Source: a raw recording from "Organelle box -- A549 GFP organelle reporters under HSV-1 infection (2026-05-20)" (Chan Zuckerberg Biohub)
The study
Live human A549 lung adenocarcinoma cells, each well carrying one of eight GFP-tagged organelle markers, are left uninfected or infected with mCherry-tagged herpes simplex virus 1 (HSV-1) at MOI 3 and filmed on a spinning-disk confocal.

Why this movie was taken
It is one of 14 fields of infected well C4 with the EEA1 marker; 9 fields of well D4 are the uninfected control. Nobody selected it for what it shows. Top left: GFP-tagged EEA1 (early endosomes), a maximum projection that may not span the cells' full depth. Top right: label-free phase reconstructed from brightfield. Bottom left: virus mCherry, which fills infected cells. Bottom right: Hoechst (DNA). All but GFP are single planes. Eight frames, 3 h apart, 0 to 21 h after virus addition; 0.349 µm per pixel. Frames without cells in focus are black; the caption's "4" probably means frame number 4, but this and where counting starts are unsure. Contrast is fixed, gamma 0.7; bright parts can saturate. Bleaching, drift and focus are uncorrected. Cells may move, divide or detach unseen between frames; fields may overlap and are not independent replicates.

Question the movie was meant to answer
Do the EEA1 signal, cell shape, nuclear DNA stain and virus mCherry change over 21 h after virus addition, and if so when and in which cells?

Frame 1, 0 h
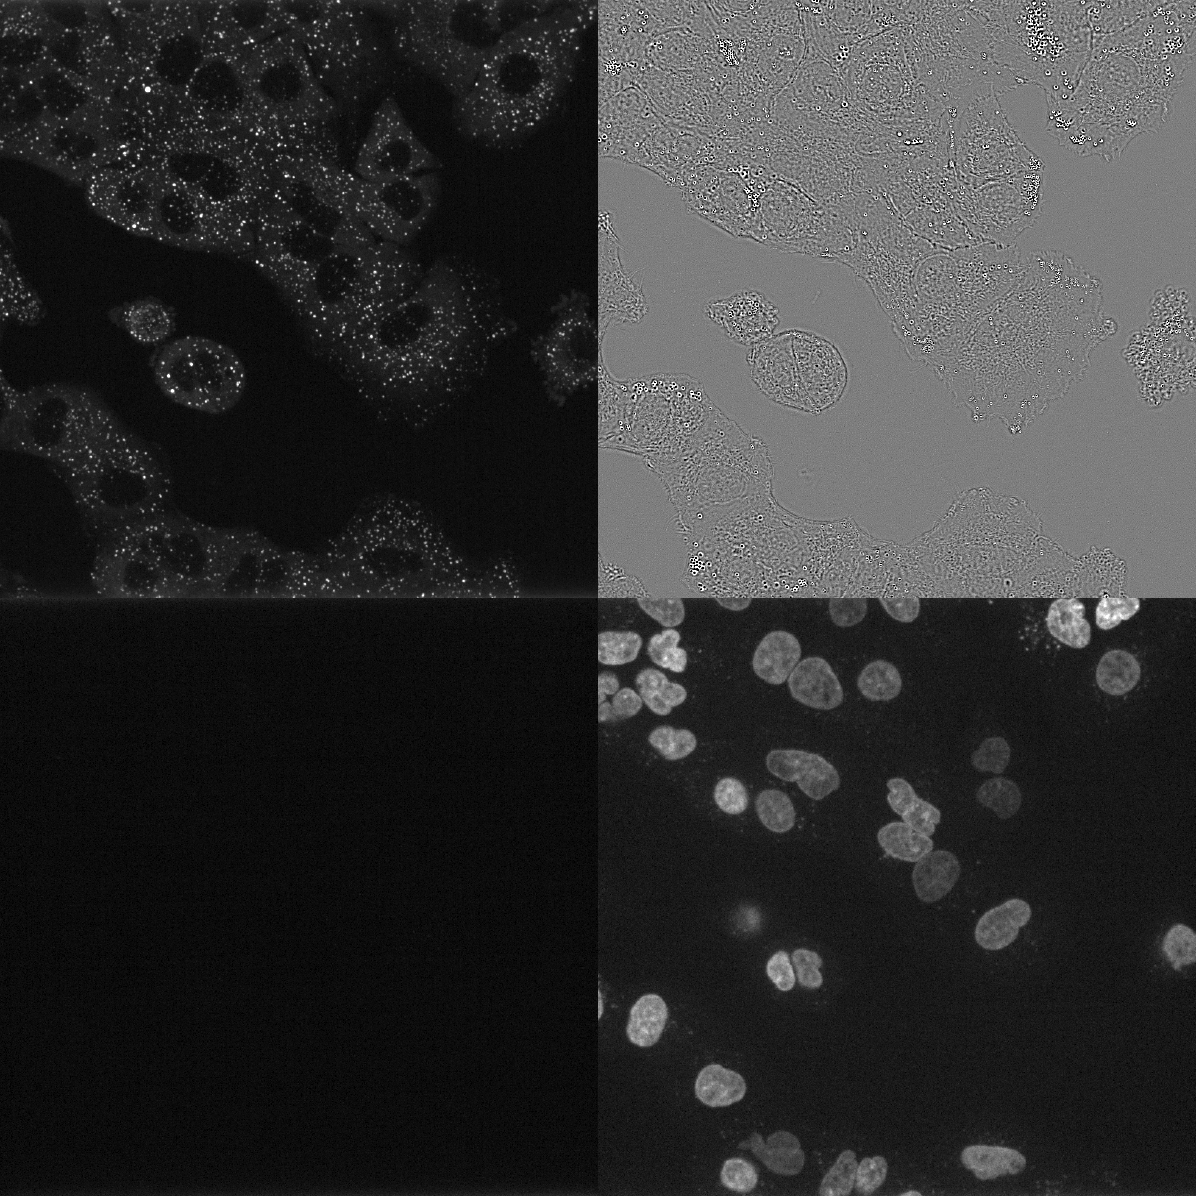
These A549 lung carcinoma cells are growing as epithelial islands with open substrate between them, and their early endosomes are marked by GFP-EEA1. EEA1 is a long tether that binds Rab5 and the lipid PI3P on early endosomes, capturing incoming vesicles so they can fuse and their cargo be sorted for recycling or degradation. The puncta therefore report EEA1-bearing endosomes, while the dim haze that outlines dark nuclei is probably unbound cytosolic protein.

HSV-1 enters by fusion at the plasma membrane or after endocytosis, depending on cell type, then sends its DNA into the nucleus for transcription and replication. The experiment asks whether that takeover alters endosomes, cell shape and chromatin, with mCherry reporting viral gene expression.

At this point the cells look uninfected by every readout. No mCherry is detectable, as expected before new viral protein accumulates, although this cannot show which cells virus has reached. Endosomes are small, numerous and scattered through the cytoplasm, cells are flat with thin spread margins at free edges, and nuclei have textured chromatin, some of them lobed. A compact pair in the gap, with two small nuclei separated by a straight boundary, is probably recently divided daughters; the small rounded cell touching it has a blurred nucleus, probably because it sits above the focal plane.

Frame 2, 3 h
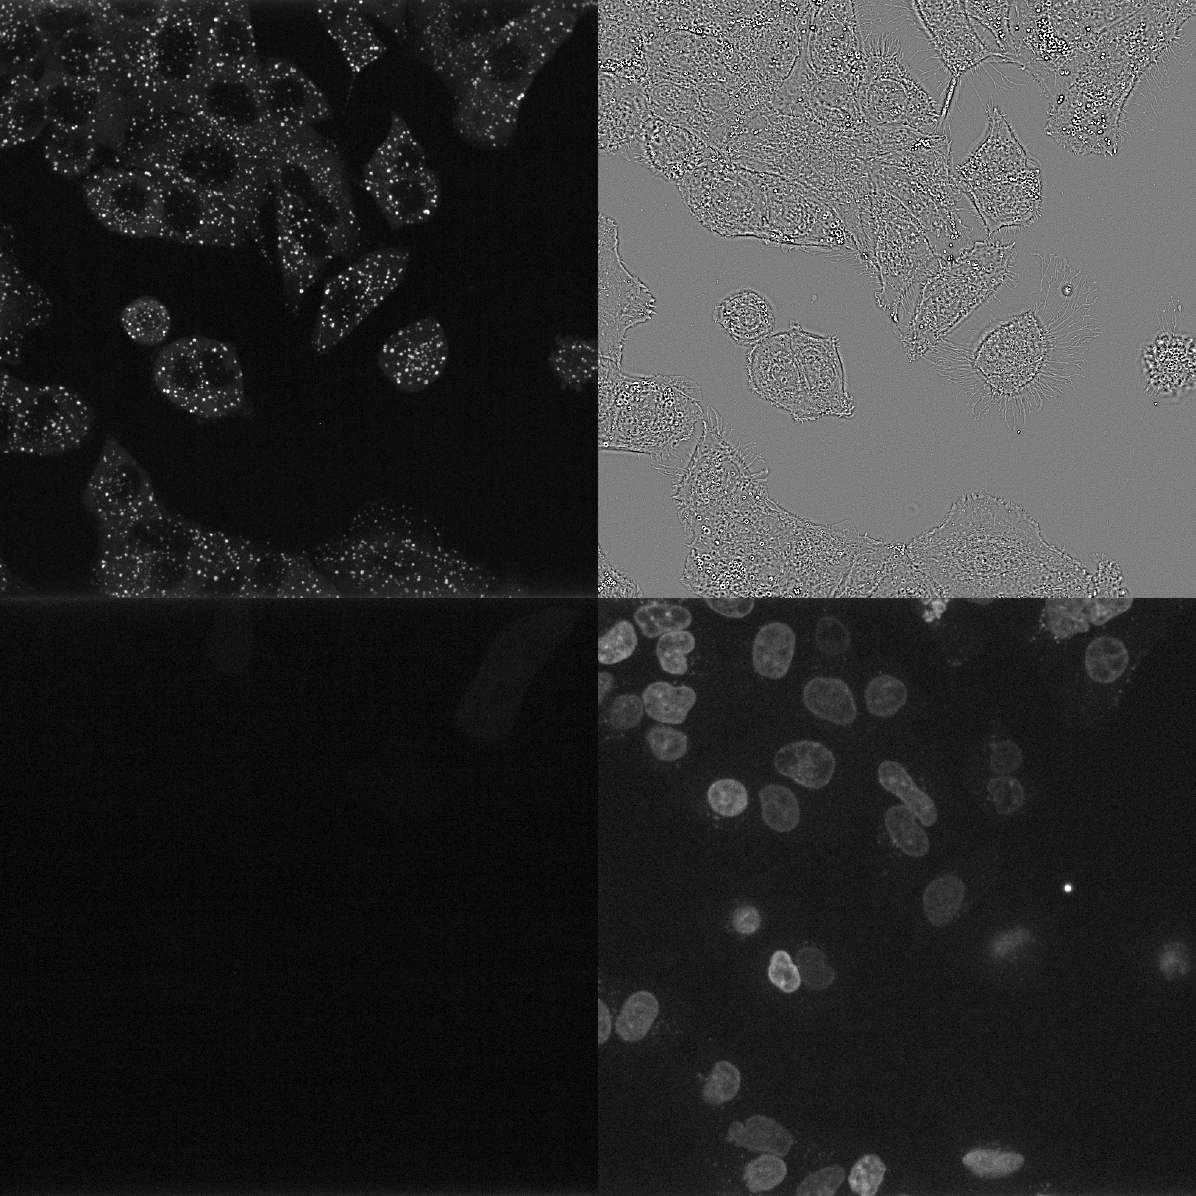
Infection has become detectable in two cells: faint mCherry now fills one cell in the upper island and a larger one at the facing island's margin, with a barely measurable trace in the peaked pair, so viral genes are probably being expressed there. In the two clear cells, DNA stain is weak inside the nucleus and picks out its rim, more patchily in the larger cell. Nuclei without mCherry have dimmed too: typical stain has halved, against a fall of 4 to 15% in uninfected wells, and one nucleus of the compact pair has lost most of its stain. Bleaching alone cannot explain this, so chromatin may be changing before the reporter shows, though focus could contribute.

The bigger change is contraction. The broad leading cell has pulled into a compact body, roughly a fifth of its spread area, ringed by retraction fibres, thin tethers left at old adhesions. Neighbours have narrowed and parted, and cells now cover 44% of the field instead of 55%. Uninfected wells do not collapse like this, so exposure to virus or its inoculum is the likely trigger, perhaps with infection below detection.

EEA1 puncta are about 30% brighter, even in the compact pair, which has not shrunk. Uninfected wells show no such rise. Greater thickness could crowd puncta in projection but would not by itself brighten each one, so endosomes may be merging, clustering or holding more EEA1.

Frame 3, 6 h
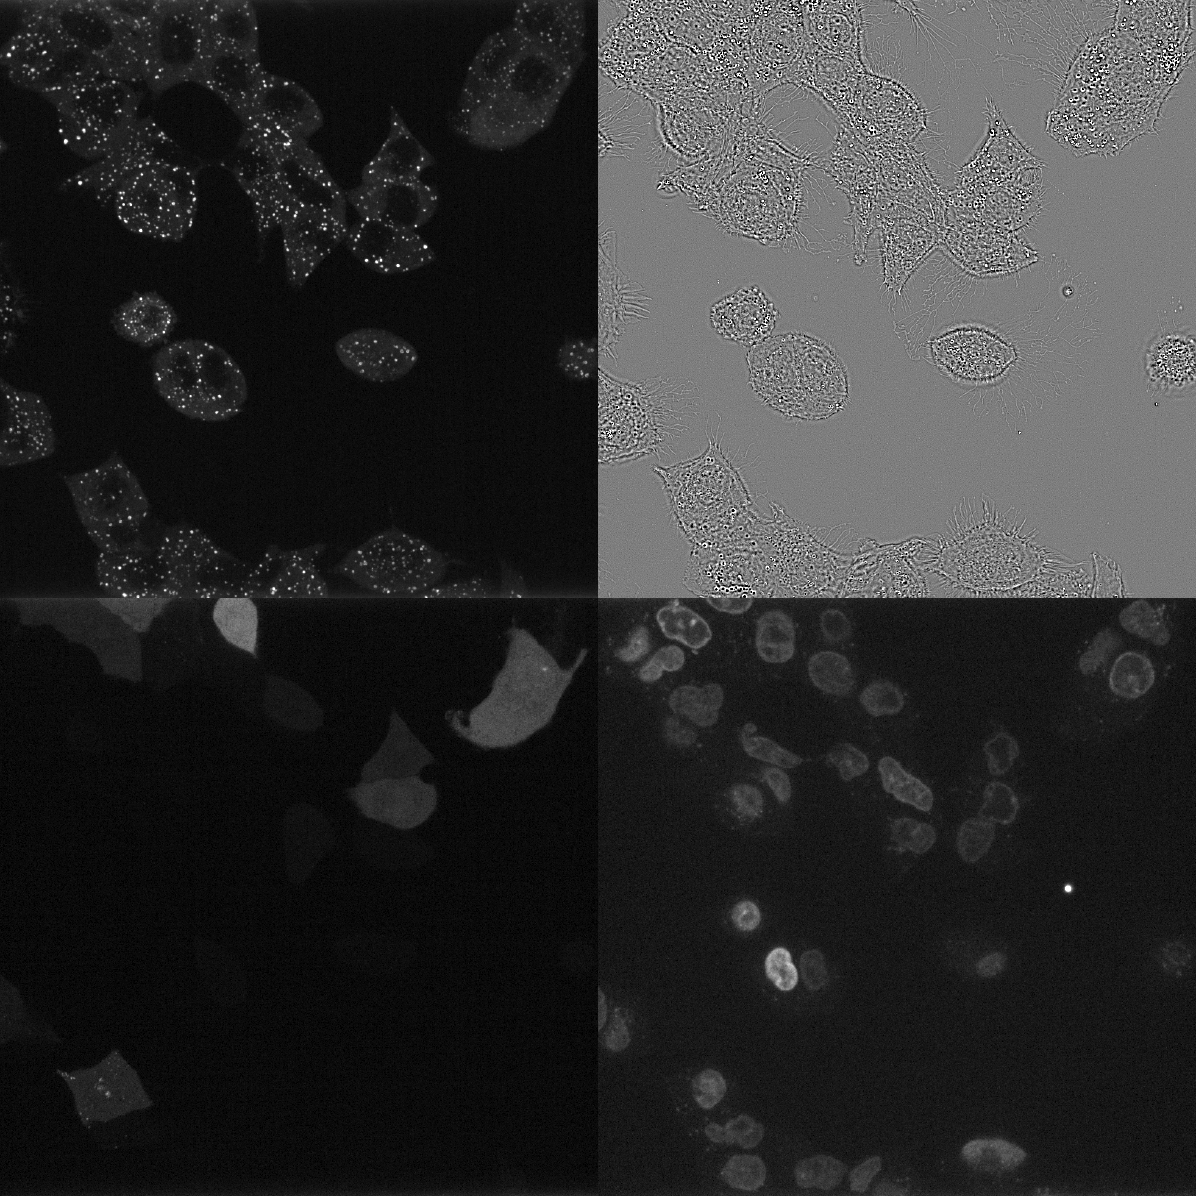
Viral gene expression has risen and spread: mCherry is now strong in the two cells that first showed it, intermediate in the peaked pair, several island cells and a lower-island cell that already carries small mCherry spots, and faint in others. This staggered onset probably reflects differences in viral dose and in how soon each genome becomes active; in Vero cells given the same virus at MOI 5, onset also differed by more than 3 h (PMC5671993).

The DNA change now looks viral as well as optical. In the large bright cell, the peaked pair and an mCherry-positive island cell, chromatin lines the nuclear rim around dim interiors, as expected when growing replication compartments displace it (PMC6832731). Over a third of nuclei now have dim centres, against about a tenth or fewer in uninfected wells. In the compact pair, the dimmer-stained cell has faint mCherry while its brighter-stained partner has none, so stain loss preceded the reporter there.

EEA1 loss has begun. The large cell's puncta are fewer and weaker over a persistent haze, and the field holds about 40% fewer bright puncta than at the start, while uninfected wells keep theirs, so bleaching is not the main cause. Contraction continues, opening a fibre-crossed hole in the island. The isolated contracted cell now has faint mCherry, supporting infection below detection earlier, but the retracting cell on the lower island still has none.

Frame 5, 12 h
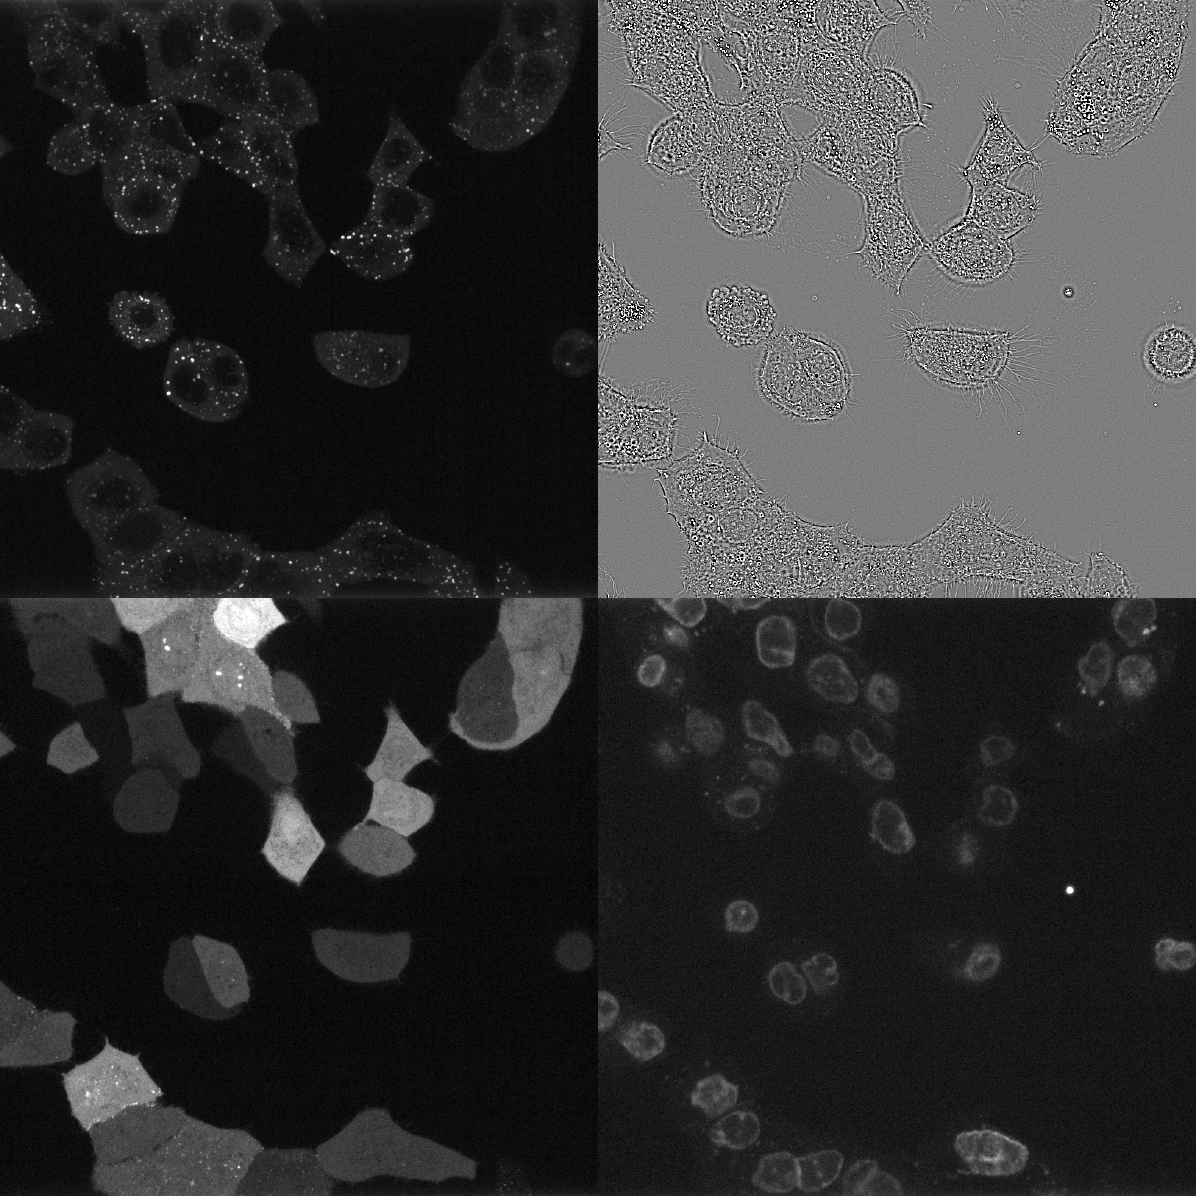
Viral gene expression now reaches most cells: mCherry has brightened in the early expressers and appeared in many that had none, including both members of the compact pair. Since cells start unequally at MOI 3, late onset could reflect slow primary infection or spread from neighbours.

In the pair, the lagging partner's bright DNA stain has fallen to a rim as its mCherry rose, consistent with chromatin displacement. The small rounded cell beside it has lost about half its stain without detectable mCherry. Uninfected nuclei fade more slowly over these six hours, so it may be infected below detection, as the dimmer partner was earlier, although focus cannot be excluded.

EEA1 endosomes are fading, most clearly in the strongly expressing diamond-shaped cell, where puncta have largely given way to haze. Across the field bright puncta have thinned from about five to three per 100 µm² of cell, whereas uninfected wells stay at six to seven. An mCherry-negative cell at the field edge also keeps bright puncta, so EEA1 release from endosomes, or loss of EEA1 or of endosomes themselves, is linked to infection rather than to bleaching.

Contraction has paused: total cell cover has not fallen further. The isolated cell has broadened, and the lower-island cell that was retracting is now flat and mCherry-positive, so infection below detection remains possible for its earlier retraction.

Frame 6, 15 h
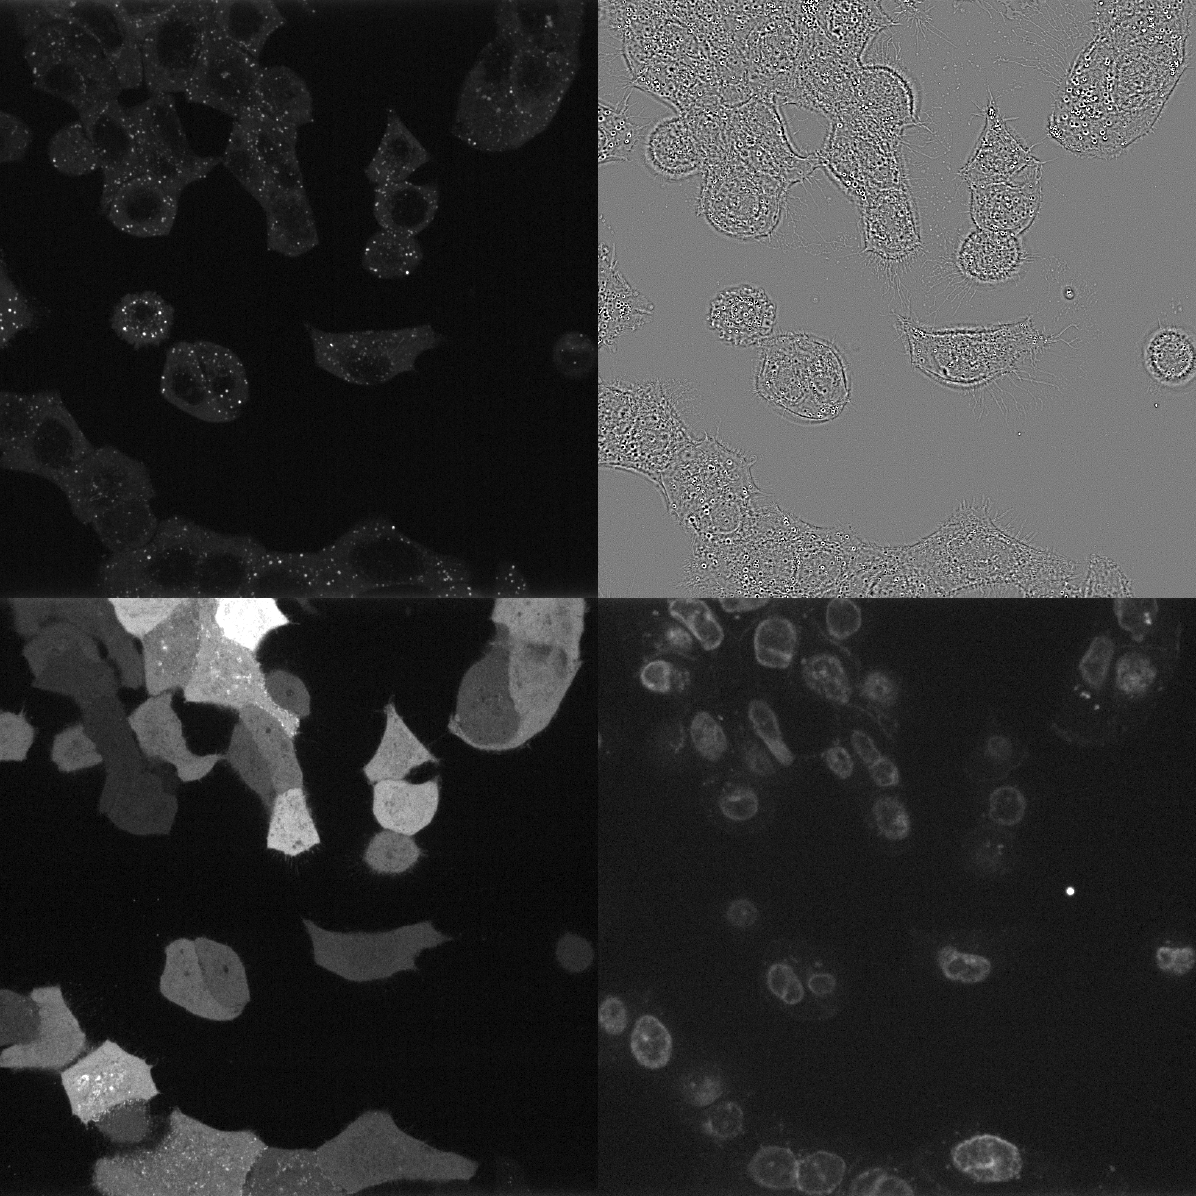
Some late-starting infections are catching up while others stall. In the compact pair, the lagging partner's mCherry has risen about fourfold and now outshines its sister, which has changed little, so a later start did not mean a weaker infection. The island cell beside the hole has brightened about threefold. Yet the dim cell below the hole and the small round cell at the opposite field edge barely change, so infected cells are settling at very different levels of viral expression.

As the lagging partner's mCherry rose, its EEA1 puncta became fewer and dimmer, while the still mCherry-negative rounded cell beside it keeps bright ones, though fewer than before. This again favours infection-linked endosome change over uniform bleaching.

mCherry spots have multiplied in an upper-island cell and a spread lower-island cell, and have clustered in the bright lower-island cell, where they cover about twice the earlier area. They could be viral protein assemblies or mCherry in lysosomes; they do not coincide with EEA1, so they are probably not early endosomes.

Adhesion is still being remodelled. The diamond-shaped cell has pulled in and lost contact with the trio, whose lowest cell has rounded up amid retraction fibres, and the island hole has widened. Yet the isolated infected cell has extended a new protrusion, so infection has not abolished spreading.

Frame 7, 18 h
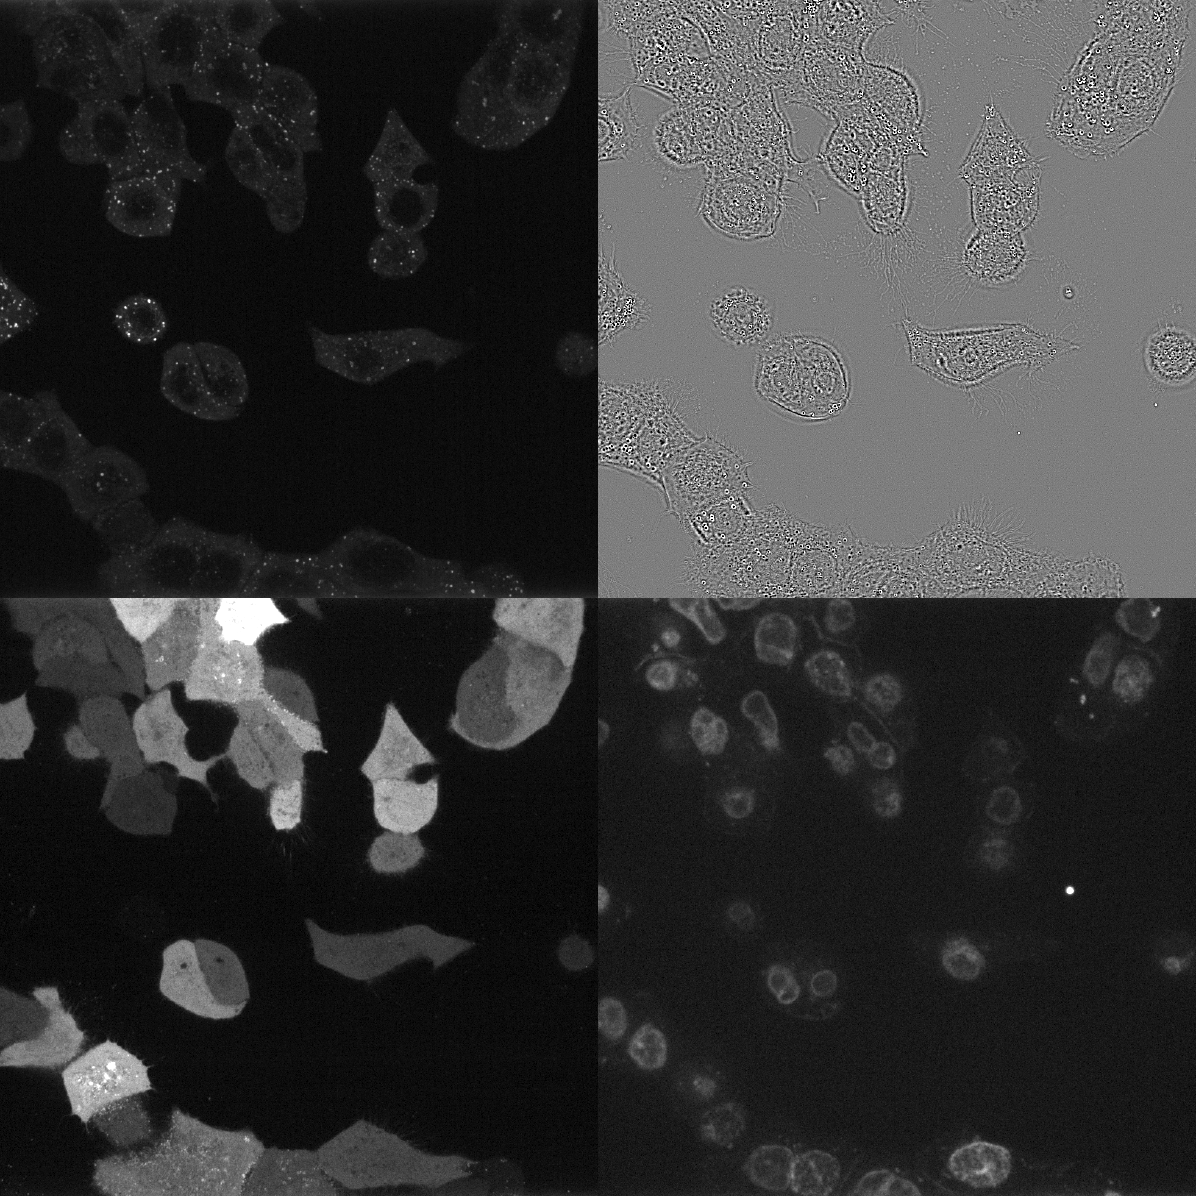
Viral protein is still accumulating unevenly, and no tracked cell has clearly burst or detached by 18 h. In the compact pair, the late starter has brightened again by about half while its sister has changed little, as though the sister's expression has plateaued; two dim neighbours beside the island hole have nearly equalised. The small rounded cell may now show a trace of mCherry, so it is no longer a secure uninfected comparison.

That cell and the mCherry-negative cell at the field edge nevertheless keep bright EEA1 puncta, whereas puncta fade further in the pair and trio. This strengthens the link between sustained viral expression and loss of EEA1 from endosomes, or of endosomes themselves. In the pair the cytosolic haze has not risen as puncta vanish, so simple release of EEA1 into the cytosol does not account for all of the loss.

The bright cell at the island's tip has contracted sharply, leaving mCherry-filled retraction fibres, and the bridge closing the hole has thinned to a thread or parted, so junctions and adhesions are probably yielding to tension. The isolated infected cell instead has lengthened its tapered protrusion. In the bright lower-island cell, mCherry clusters have gathered into a more compact bright mass without clearly gaining total area, which suggests coalescence more than continued growth.

